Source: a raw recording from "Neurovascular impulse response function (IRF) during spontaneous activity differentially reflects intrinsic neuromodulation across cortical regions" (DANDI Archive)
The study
The authors use widefield imaging of dorsal cortex in awake, head-fixed mice to ask whether the coupling between spontaneous neuronal activity and haemodynamics depends on neuromodulation by norepinephrine or acetylcholine. Pupil, whisking and body movement track arousal.

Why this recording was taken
It is one of many resting-state recordings, not chosen for its content; no stimulus is given. Female Thy1-jRGECO1a mouse, windows over both hemispheres, anterior up (the picture may be rotated or mirrored). Three panels show the same field: left, population neuronal calcium (jRGECO1a); middle, acetylcholine (GRAB-ACh); right, total haemoglobin (blood volume, from reflectance). Grey levels are change from each pixel's clip median: brighter is more, darker less; black outside is masked. Single cells are not resolved. The clip covers 54 s in 181 frames, about 0.3 s apart; in the middle and right panels every other frame is interpolated. Maps are smoothed and fluorescence is corrected for haemoglobin absorption, but vessel artefacts can remain; motion and bleaching are uncorrected. No scale. Pupil is 23-32% of eye diameter until 30 s, 42-46% at 30-38 s, then 33-39%; whisking and body movement peak at about 30-32 s.

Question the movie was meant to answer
How do calcium, acetylcholine and blood volume vary across cortex over time, and how do they relate to each other and to arousal?

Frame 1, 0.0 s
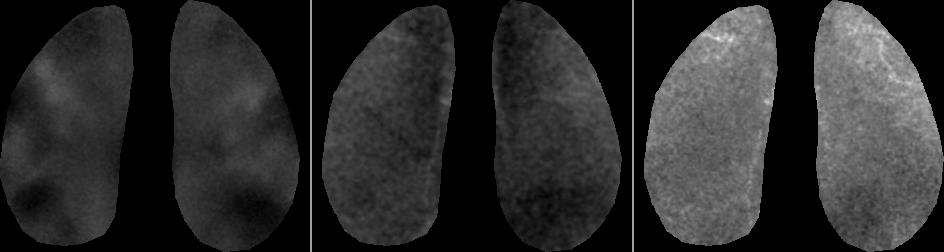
The dorsal cortex of an awake, resting mouse is at work here, with both hemispheres in view. In Thy1 lines, jRGECO1a is mostly in pyramidal neurons, so its signal reports the summed calcium entry that accompanies their spiking and local synaptic activity. GRAB-ACh reports extracellular acetylcholine, released in cortex mainly by basal forebrain axons. Total haemoglobin follows blood volume. In other work, active neurons and their neighbours relax arteriolar smooth muscle, so blood volume rises a second or so after calcium, while arousal-linked norepinephrine can constrict the same vessels. The experiment asks whether that coupling holds steady or shifts with neuromodulatory state.

The mouse starts in low arousal, with a small pupil. Pyramidal populations are unevenly active: calcium is higher in anterolateral bands and low in posterolateral patches, roughly mirrored across the midline, as expected when callosal and shared subcortical inputs coordinate matching areas. Acetylcholine seems low throughout, lowest in medial frontal and right posterior cortex, which fits quiet rest. Blood volume is comparatively high and more uniform, so it does not simply copy the calcium map; it may still reflect earlier activity. The bright branching lines at the front are probably surface vessels, where dilation or slight movement could both raise the signal. The fainter streaks in the acetylcholine close-up could be residual vessel artefact.

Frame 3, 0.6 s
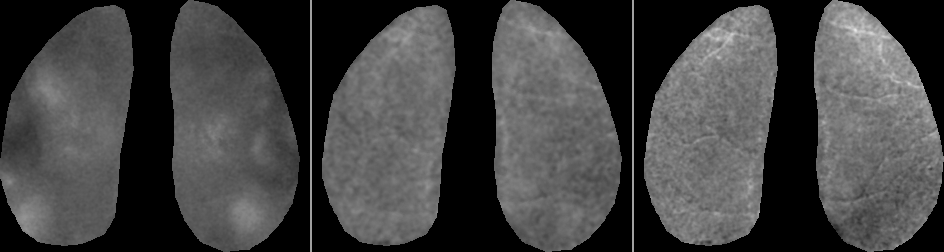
Pyramidal populations in posterolateral cortex, probably visual areas, swing from low to high calcium within 0.6 s. Activity first rises along the lateral posterior margin, more broadly in the left hemisphere, then settles into a matching patch on each side. The left anterolateral focus dims and returns, while calcium rises modestly across most of the rest of cortex. Such quick, mirrored switching suggests synchronous synaptic drive through callosal or thalamocortical loops, as in the slow fluctuations of quiet rest.

Acetylcholine rises almost everywhere, filling in the medial frontal and right posterior lows. Diffuse basal forebrain release could do this, but the pupil stays small, so the earlier low was a passing trough rather than a sign of sustained rest. A shared optical shift is also possible.

Blood volume barely changes over the newly active patches, and the right posterior one stays low, as expected if vessels lag. Surface vessels stand out more, also faintly in the acetylcholine map, probably from slight movement or pulsation.

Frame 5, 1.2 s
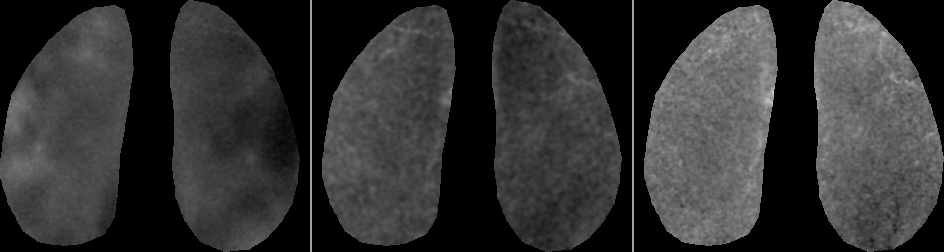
The posterolateral populations shut off as abruptly as they switched on: by 0.9 s both patches have fallen to or below their surroundings, so this was a brief synchronous burst, probably ended by recurrent inhibition or loss of shared drive. Activity then becomes lopsided. Right anterolateral and lateral neurons are active at 0.9 s while the left anterolateral focus is low; by 1.2 s the right lateral cortex is strongly depressed and the left lateral cortex stays active. Callosal coupling evidently does not force the hemispheres to match at every moment.

Acetylcholine drops across cortex by about 2%, most in right medial frontal areas, undoing the earlier rise. Blood volume changes far less (0.7 to 0.4 µM), so haemoglobin alone is a weak explanation. Less basal forebrain release plus breakdown by cholinesterase fits; a shared optical shift, such as slight movement, remains possible.

Blood volume does not rise over the right posterior patch, still too soon for a vascular response. Surface vessels fade, and a spot at the left midline edge brightens in both the blood and acetylcholine maps, suggesting vessel artefact or movement.

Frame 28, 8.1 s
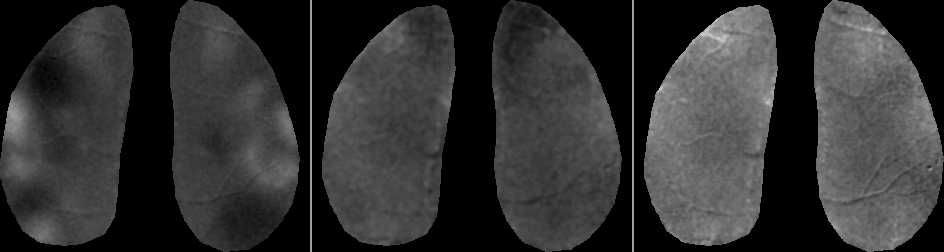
Pyramidal populations keep trading activity among regions. Right lateral and medial frontal neurons fire at 1.8 s around a deeply quiet centre, and both lateral margins at 3.0 s; then central foci fire on both sides at 3.3 s, stronger on the left. Central firing also gives way and returns later: by 4.8 s anterolateral foci and posterior margins are active, left lateral cortex leads at 6.9 s, wide central and posterior cortex fires at 7.5 s, and by 8.1 s both lateral regions are high. Interhemispheric coupling comes and goes, probably as shared and local drive compete.

Acetylcholine does not reproduce this mosaic, but its medial frontal signal rises by about 3% on both sides at 3.6 s, just after the central burst, and falls back by 4.2 s. Frontal blood volume falls slightly meanwhile, so a brief cholinergic pulse is likely. Body movement is raised at 2-4 s although the pupil stays small, so a small movement may drive both.

Blood volume dips broadly at 4.8-5.4 s and recovers by 6.0 s, without matching calcium patches. Right posterior blood volume does brighten at 5.7 s, perhaps following local activity, but acetylcholine brightens there too. Dark vessels shared by both maps confirm residual vascular contamination.

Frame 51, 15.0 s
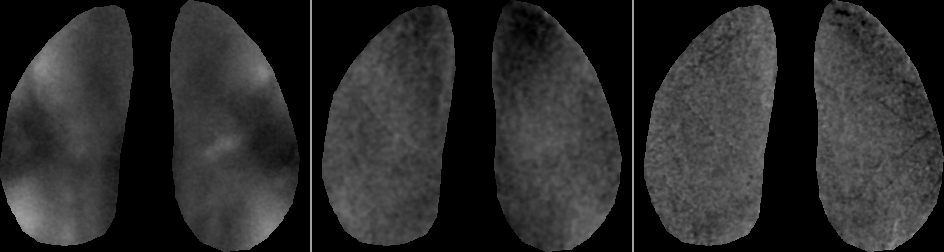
Cortex alternates between widespread bursts and near-complete silence. At 9.3 s pyramidal populations fire together across posterior and medial cortex, most intensely in a right centromedial focus, probably somatosensory or parietal cortex; a second pulse lights mirrored central foci at 9.9 s before calcium collapses at 10.5 s. At 12.3 s most of cortex falls silent, the deepest low so far, and at 12.9 s an equally strong central burst follows. Such alternation resembles the up and down states of low arousal.

Medial frontal acetylcholine jumps at 9.6 s and again at 13.2 s, each within about 0.3 s of a burst, and is low around the silence. Blood volume does not jump at 9.6 s, favouring real release. Body movement is raised at 8-10 and 12-14 s and low at 10-12 s, so brief movements may drive bursts and release together while the pupil stays small.

Blood volume gives a weak plausible response: vessels in central cortex brighten at 10.2-10.8 s, and at 11.4 s central and posterior cortex exceeds frontal cortex, 1-2 s after the burst. The later rise at 13.8 s is too global to localise.

By 15.0 s the mirrored state of 4.8 s returns: anterolateral and posterior populations active, lateral ones quiet, suggesting a recurring network configuration.

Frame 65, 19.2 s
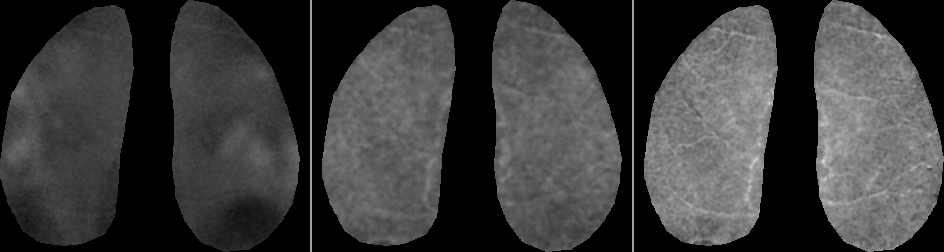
Pyramidal populations pass bursts rapidly among regions, then settle into a quieter state. At 15.3 s the mirrored pattern turns into a wide burst with an intense right central focus, and by 16.5 s left lateral neurons are active while right centrolateral cortex is depressed. Both anterolateral foci reactivate at 17.1 s, supporting a recurring configuration. They go quiet as a left central focus fires at 17.7 s, and a right central focus, probably also somatosensory, joins at 18.0 s together with left lateral neurons. By 19.2 s calcium is mostly low, lowest at the right posterior pole, probably because shared excitatory drive has waned.

Acetylcholine stays low in medial frontal cortex through 18.0 s, then rises by 3-4% at 18.6 s, just after the central firing. Frontal blood volume lacks a matching trough, so release may have changed locally, without pupil dilation. Body movement is low at 16-18 s, so overt movement is not an obvious trigger.

Blood volume rises broadly by 19.2 s, somewhat more in central than frontal cortex, perhaps a delayed response to firing at 17.7-18.0 s. Vessels flip from dark to bright within 0.6 s in both maps, too fast for dilation alone; pulsation or movement is likelier.

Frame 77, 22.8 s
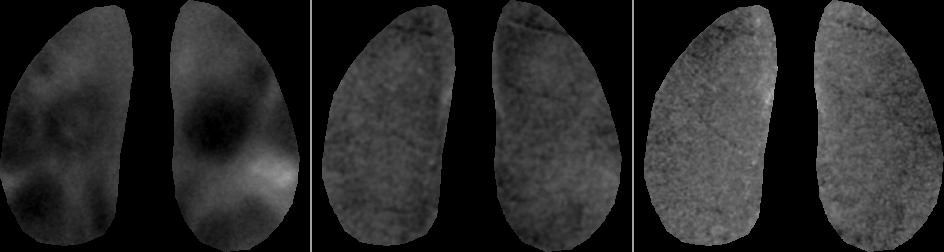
Pyramidal populations recruit each other into another widespread burst. Left posterolateral neurons fire first at 19.8 s while both lateral cortices are quiet; lateral bands join at 20.1 s, and by 21.0 s most central and posterior cortex is active in both hemispheres, strongest on the left. The burst fades by 21.6 s, starting posteromedially, and central cortex is depressed on both sides by 22.2 s. By 22.8 s a right posterolateral band fires beside a deeply quiet central area, probably reflecting inhibition or lost shared drive.

Acetylcholine surges in medial frontal cortex on both sides at 21.0 s, by 4-5%, and is mostly gone by 22.2 s. Local calcium is not correspondingly high and blood volume brightens only faintly there, so this is probably regional cholinergic release. It coincides with raised body movement at 20-22 s, and the pupil edges up only to 29-32% at 20-24 s, so a small arousal fluctuation probably drives both burst and release.

Blood volume peaks at 21.6 s, a plausible lag. But it had already collapsed by 19.8 s, so my delayed-response reading at 19.2 s looks weak; these swings may be partly pulsation or movement.

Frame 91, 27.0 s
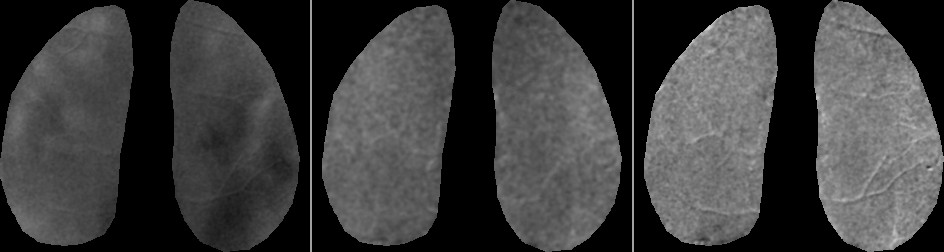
Pyramidal populations fire another synchronous burst at 23.4 s, strongest in right central cortex, probably somatosensory. The intense focus lies at the edge of the area that was still deeply quiet 0.3 s earlier, so recovery from that lull may have favoured it. A weaker left central focus joins, consistent with callosal or shared thalamic drive. By 24.3 s the burst has collapsed. Activity then occupies the lateral margins, stronger on the left at 24.9 s, and shifts to posterolateral cortex by 25.5 s while anterolateral cortex falls silent. By 27.0 s calcium is mostly low.

Blood volume brightens over right central and lateral cortex and nearby vessels at 24.3-24.9 s. Its lag of about 1.2 s and match to the stronger hemisphere make this the best neurovascular candidate so far, although the widespread vessel contrast later also suggests movement or pulsation.

Medial frontal acetylcholine is at a trough during this burst, and body movement is low, so central firing does not always bring frontal release; internally generated bursts probably can occur without it. Acetylcholine's broader rise by 26.4-27.0 s, including frontal cortex, precedes pupil dilation, but blood volume is also high, so a shared optical shift remains possible.

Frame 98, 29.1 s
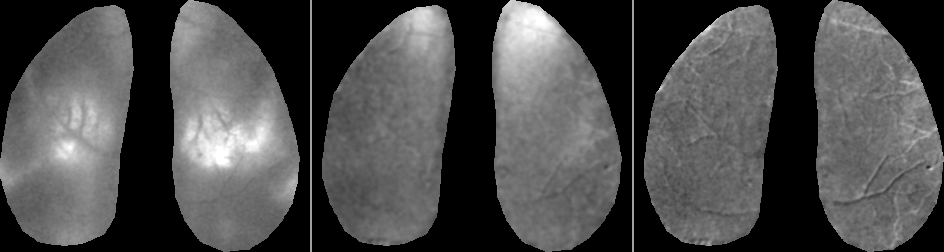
Cholinergic axons now appear to release acetylcholine strongly in medial frontal cortex, as the mouse starts to move and before the pupil dilates. The signal rises there on both sides from 27.6 s, more on the right, and stays high through 29.1 s while posterior cortex changes little. Blood volume shows no matching frontal rise, so a shared optical shift cannot easily explain it. Whisking and body movement have about doubled at 26-28 s compared with 24-26 s, so release accompanies early behavioural activation rather than preceding all of it; in other work, cholinergic axons become active almost exactly at whisking onset [PMC10238096].

Calcium stays low at first. A right lateral band, perhaps whisker somatosensory cortex, then strengthens from 28.2 to 28.8 s. By 29.1 s pyramidal populations fire intensely in central cortex on both sides, probably in limb and trunk somatosensory areas as movement grows toward its 30-32 s peak. Acetylcholine leads this burst by about 1.5 s and may prime it, but the two maps differ and order alone cannot prove cause.

Blood volume does not yet rise over the burst, as expected if vessels lag; its 27.6 s drop with sharp vessel edges suggests movement.

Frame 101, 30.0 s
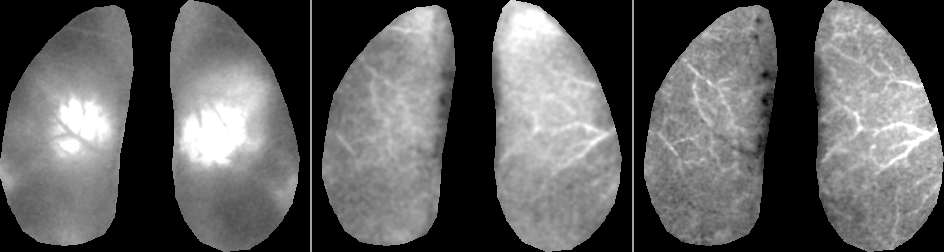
Pyramidal populations in central cortex drive the largest calcium burst so far. The right medial core intensifies first, then by 29.7 s activity extends forward and laterally, absorbing the lateral band; by 30.0 s it retreats toward the core. The left focus follows the same course but covers less than half the area at its widest. Movement-related sensory or motor drive to limb and trunk areas probably sustains it. Right posterior calcium drops back sharply by 30.0 s, perhaps through inhibition, but right anterolateral neurons remain active well above rest.

Vessels respond in two directions. Branches over cortex brighten by 30.0 s, strongest on the more active right side, after a broad blood-volume dip at 29.4 s. They branch inward from the lateral margin like middle cerebral artery branches, and lack the paired edges seen at 29.1 s, so arterial dilation about a second after burst onset is plausible. Vessels along the midline darken instead, probably draining or meningeal veins emptying; in other mice these lose blood at movement onset before cortical volume rises [PMC11931294]. Movement may still contribute.

Acetylcholine remains high in medial frontal cortex, consistent with continuing release. Its spread backward coincides with rising blood volume and carries the same vessel pattern, so that part may be residual haemoglobin artefact.

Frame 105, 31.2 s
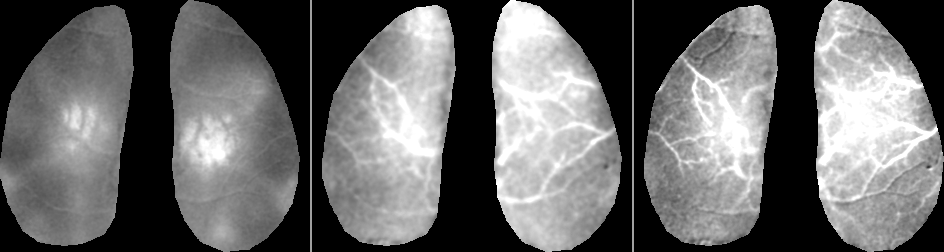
Blood now floods the central cortex that has been firing since 29.1 s, the clearest neurovascular response so far. Branching vessels brighten steadily from 30.3 s, then the tissue between them fills by 31.2 s, around the calcium foci on both sides and more on the more active right. This progressive, focal rise, about 2 s after burst onset, strengthens the arterial dilation reading at 30.0 s. Some transverse vessels stay dark, perhaps veins or movement edges.

Central pyramidal populations fire in pulses: calcium drops on both sides at 30.3 s, returns at 30.6-30.9 s and fades again by 31.2 s. Intermittent limb or trunk movement probably drives this. Blood volume keeps climbing through the lull, as expected if vessels integrate activity over seconds.

Acetylcholine stays high frontally and rises across cortex as pupil, whisking and movement increase, so arousal-linked release is likely spreading. Its strong central vessel pattern, however, means haemoglobin or movement artefact contributes, making the true release outside frontal cortex uncertain.

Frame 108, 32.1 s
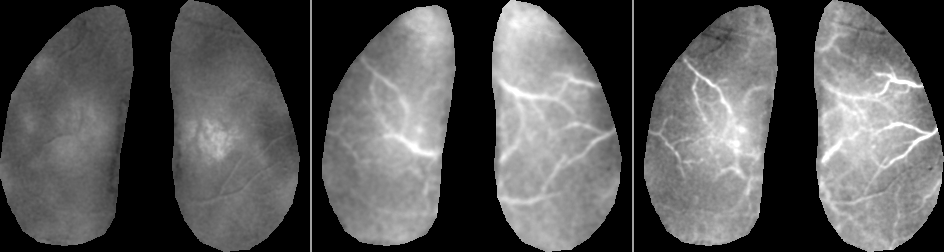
Pyramidal populations in central cortex are easing off their movement-linked burst, and the left side falls first. The left anteromedial focus dims from 31.5 s, while neurons just behind it and a left lateral patch stay active until 31.8 s. By 32.1 s calcium has dropped across most of cortex, leaving a weaker right core. Sensory or motor drive is probably waning around the reported movement peak, although some of the abrupt global fall may be optical.

Blood volume starts to decline from its 31.2 s peak, but slowly: central tissue still holds about 3.3-3.5 µM above its median at 31.8 s, and the branching vessels, probably arteries, stay bright. Its peak comes after the main calcium peaks at 29.7 and 30.6 s, as expected if vessels follow activity with a delay; the calcium lull at 30.3 s could also contribute to the decline. Frontal volume is lower, especially on the left, which could reflect arousal-linked constriction.

Acetylcholine stays high in medial frontal cortex to 31.8 s, then eases. Left frontal blood volume is low relative to the centre, so continued cholinergic release there is plausible; the vessel pattern elsewhere remains suspect.

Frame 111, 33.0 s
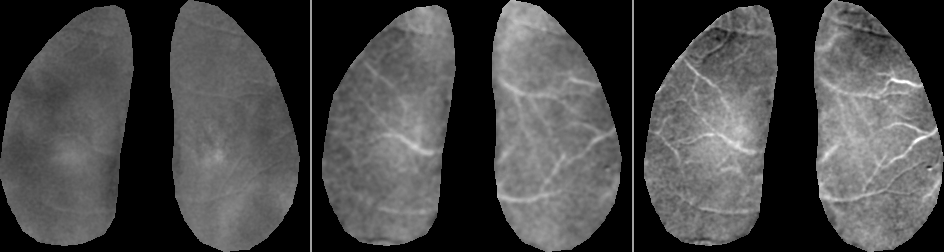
Central pyramidal populations weaken in pulses rather than stopping at once. The right core dims at 32.4 s while a small right lateral posterior patch fires, then weak activity returns across central and posterior cortex on both sides at 32.7 s. By 33.0 s only small, roughly mirrored central foci remain, set slightly behind the earlier cores, probably because movement-related drive is fading while some shared drive persists.

Acetylcholine falls across cortex, most steeply by 32.4 s, and slows by 33.0 s in medial frontal cortex at roughly half its peak or less, clearer on the right. The pupil is still dilated, so release probably declines from a movement-linked peak to a lower level that goes with continuing arousal. Vessels dim with it, so part of the fall outside frontal cortex is probably optical.

Blood volume stays raised in central tissue and arterial-looking branches after calcium falls, about 1.8 µM above its median at 33.0 s, while frontal cortex drops to near baseline. This persistence supports a slow, focal vascular response. The frontal low could reflect norepinephrine constriction or movement.

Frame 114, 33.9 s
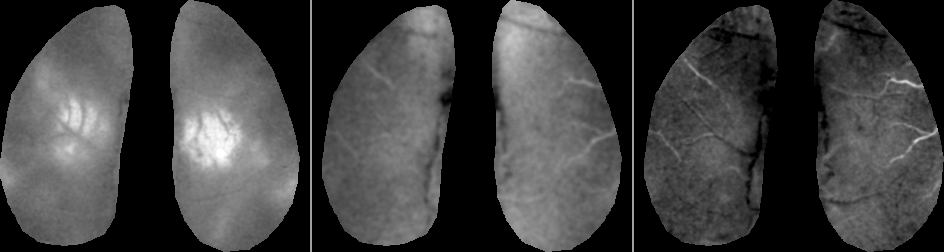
Central pyramidal populations reignite after a near-complete pause. Calcium is low on both sides at 33.3 s, returns first in the right core at 33.6 s, and by 33.9 s is intense bilaterally, larger on the right, with weaker lateral recruitment. Renewed limb or trunk movement probably drives it, with callosal or shared thalamic input engaging the left.

Blood volume falls meanwhile, too early to answer the new burst. Vessels along the midline darken progressively on both sides and are joined by a left transverse vessel that was bright at 33.0 s; they are probably veins draining toward the sagittal sinus, so not every branch I called arterial was. In other mice such draining veins lose blood early at movement onset [PMC11931294], which fits their darkening with this renewed bout. Lateral branches stay bright, consistent with lasting arterial dilation. Venous emptying, norepinephrine constriction or brain movement could explain the wider fall.

Acetylcholine stays high in medial frontal cortex, where blood volume is low. Midline vessels are dark in both maps, so this opposite frontal pattern favours continuing cholinergic release.

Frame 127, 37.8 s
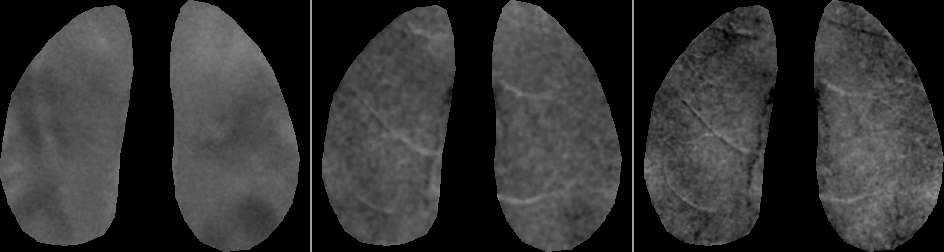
Central pyramidal populations fire in repeated but shrinking bouts, then fall quiet. At 34.5 s dominance passes to the left, whose anteromedial focus expands while the right core weakens and right lateral neurons join. Calcium collapses on both sides by 35.1 s, returns strongly on the right at 35.7 s with a smaller left partner, fires again at 36.9 s, and fades to near rest by 37.8 s. Intermittent limb or trunk movement of declining strength probably drives this.

Medial frontal acetylcholine follows these bouts. It is high at 34.2 s, falls by more than half at 35.4 s during the calcium pause, recovers by 36.0 s as firing returns, and is nearly gone by 37.8 s, about when the pupil begins to constrict. The pupil stays wide through the pause, so release tracks brief activation more closely than pupil size.

Central blood volume reaches only 0.6-0.8 µM at 34.8 and 37.2 s, about 1 s after bouts, while frontal cortex stays lower. Allowing for the shorter bouts, this is still below what the first burst would predict. Central cortex keeps its lead over frontal cortex, so a general fall in blood volume, perhaps from constriction or venous emptying, probably masks continuing local responses. Lateral arterial-looking branches lose contrast by 37.8 s as transverse vessels, probably veins, brighten.

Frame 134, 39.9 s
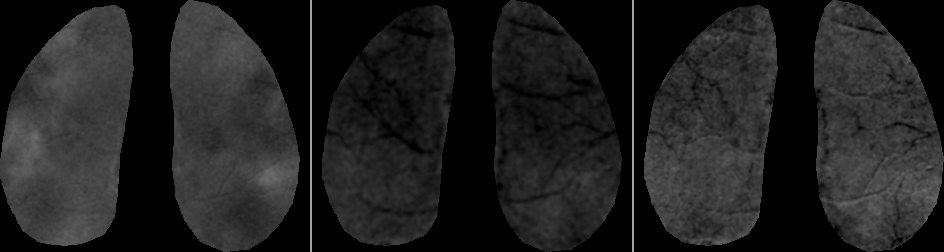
Central pyramidal populations fire once more and then go quiet. The right core stirs at 38.1 s and both central foci are active at 38.4 s, stronger on the right; by 39.0 s central cortex is depressed on both sides. Activity then moves to the posterolateral margins at 39.3 s and to mirrored lateral foci at 39.6 s, which weaken by 39.9 s. Drive to limb and trunk areas has probably waned, returning cortex to the shifting activity of quieter rest.

Acetylcholine surges again in medial frontal cortex at 38.4 s, together with the central burst, while blood volume there is low, favouring another pulse of cholinergic release. It has collapsed by 39.0 s and falls further everywhere by 39.9 s. Blood volume is already low and shows no equal decline, so reduced release as the pupil shrinks is plausible, although dark vessels show that artefact contributes.

Blood volume stays below its median throughout, with only a partial, diffuse rebound at 39.0 s, too soon to be a clear response to the burst. This sustained low after the movement bout could be a vascular undershoot or lingering constriction; calcium is only back to resting levels, so reduced firing alone does not explain it.

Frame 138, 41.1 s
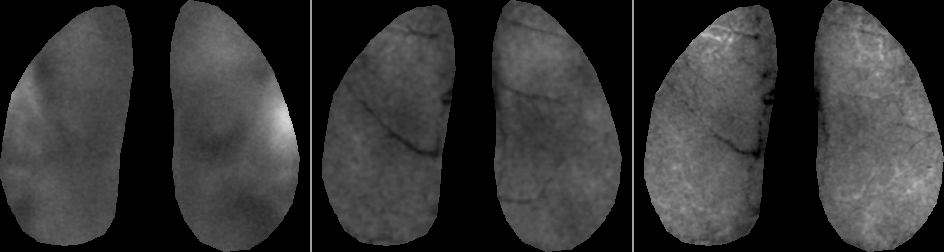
Pyramidal populations along the lateral margins take over while central cortex stays quiet. Calcium evens out by 40.5 s; a right lateral focus then fires at 40.8 s, as central and posterolateral populations are depressed, and becomes intense by 41.1 s. A weaker left lateral band joins, so callosal or shared thalamic drive probably recruits both sides of perhaps whisker or secondary somatosensory cortex.

Blood volume rises broadly from 40.5 s, most in frontal and posterolateral tissue, leaving right central cortex relatively low. That pattern could follow central calcium's fall and the posterolateral and lateral activity of 39.3-39.6 s, while the frontal rise may mean arousal-linked constriction is easing. Darkening along the midline at 41.1 s suggests movement or venous change.

Acetylcholine bottoms out at 40.2 s, then recovers everywhere, including frontally, as blood volume rises. Renewed release is possible, but this fast joint rebound weakens my 39.9 s reading of reduced release and favours a shared optical contribution.

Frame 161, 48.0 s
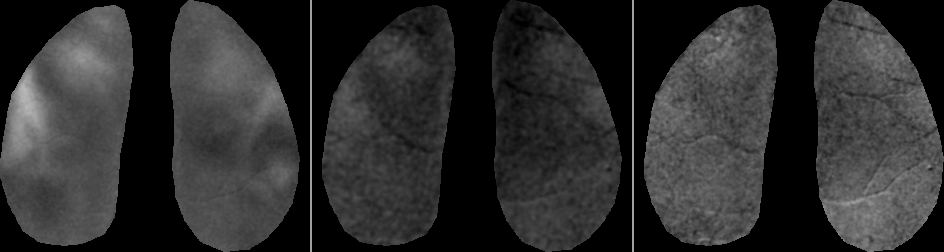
Central pyramidal populations keep returning in short bilateral bouts, each paired with frontal acetylcholine, before lateral populations take over. Both central foci fire at 41.4 s, again at 42.9-43.2 s, and at 43.8 s; between bouts the right lateral margin leads at 42.0-42.3 s. After 44.4 s central cortex is mostly quiet: mild activity spreads across posterior cortex at 45.6 s, both lateral margins fire at 46.8 s as the posterior poles fall quiet, and by 48.0 s left lateral and anterolateral populations are intensely active while the right responds weakly, probably because local drive outweighs callosal coupling. Body movement is raised at 42-44 s and low at 46-48 s, so small movements probably drive the later bouts.

Acetylcholine rises in medial frontal cortex at 41.4 s and more strongly at 43.2-43.8 s, on both sides, while frontal blood volume falls at 43.8 s, favouring cholinergic release. It is low there by 48.0 s, more on the right, although the pupil remains wider than before 30 s, so release does not simply track pupil size.

Midline vessels darken at 41.4 and 43.8 s together with central firing, probably as draining veins empty with movement. Blood volume then plunges at 45.6 s and rebounds by 46.2 s without a matching calcium change; the same vessels darken in the acetylcholine map, so movement or venous change is likelier than coupling.

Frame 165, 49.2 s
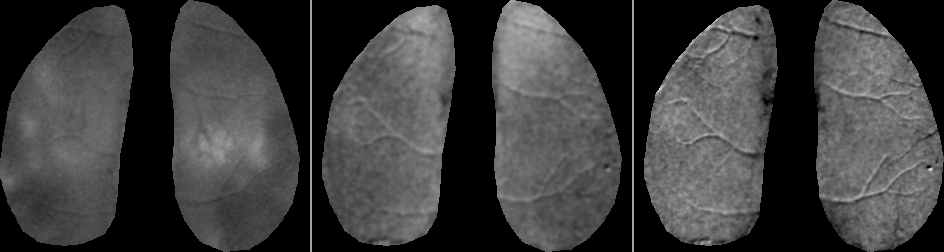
Basal forebrain axons probably release another strong pulse of acetylcholine, and activity returns to central cortex. Acetylcholine in medial frontal cortex climbs from its 48.0 s low to a sharp high on both sides by 48.6 s, strongest on the right. Blood volume shows no matching frontal jump, which favours real release. The weaker rise elsewhere by 49.2 s carries bright vessels, so it is less certain.

Left lateral pyramidal populations shut off by 48.3 s as a right central focus ignites. The left centre and posterior margins join at 48.6 s, nearly everything fades at 48.9 s, and the right focus returns with a lateral partner by 49.2 s. These pulses resemble the earlier movement-linked bouts, so a brief limb or trunk movement may drive them. Here calcium and acetylcholine rise nearly together, which weakens my 29.1 s suggestion that acetylcholine primes the burst; a shared arousal signal fits as well.

Blood volume darkens along the midline at 48.6 s, and by 49.2 s vessels have paired bright and dark edges everywhere, pointing to brain movement rather than dilation.

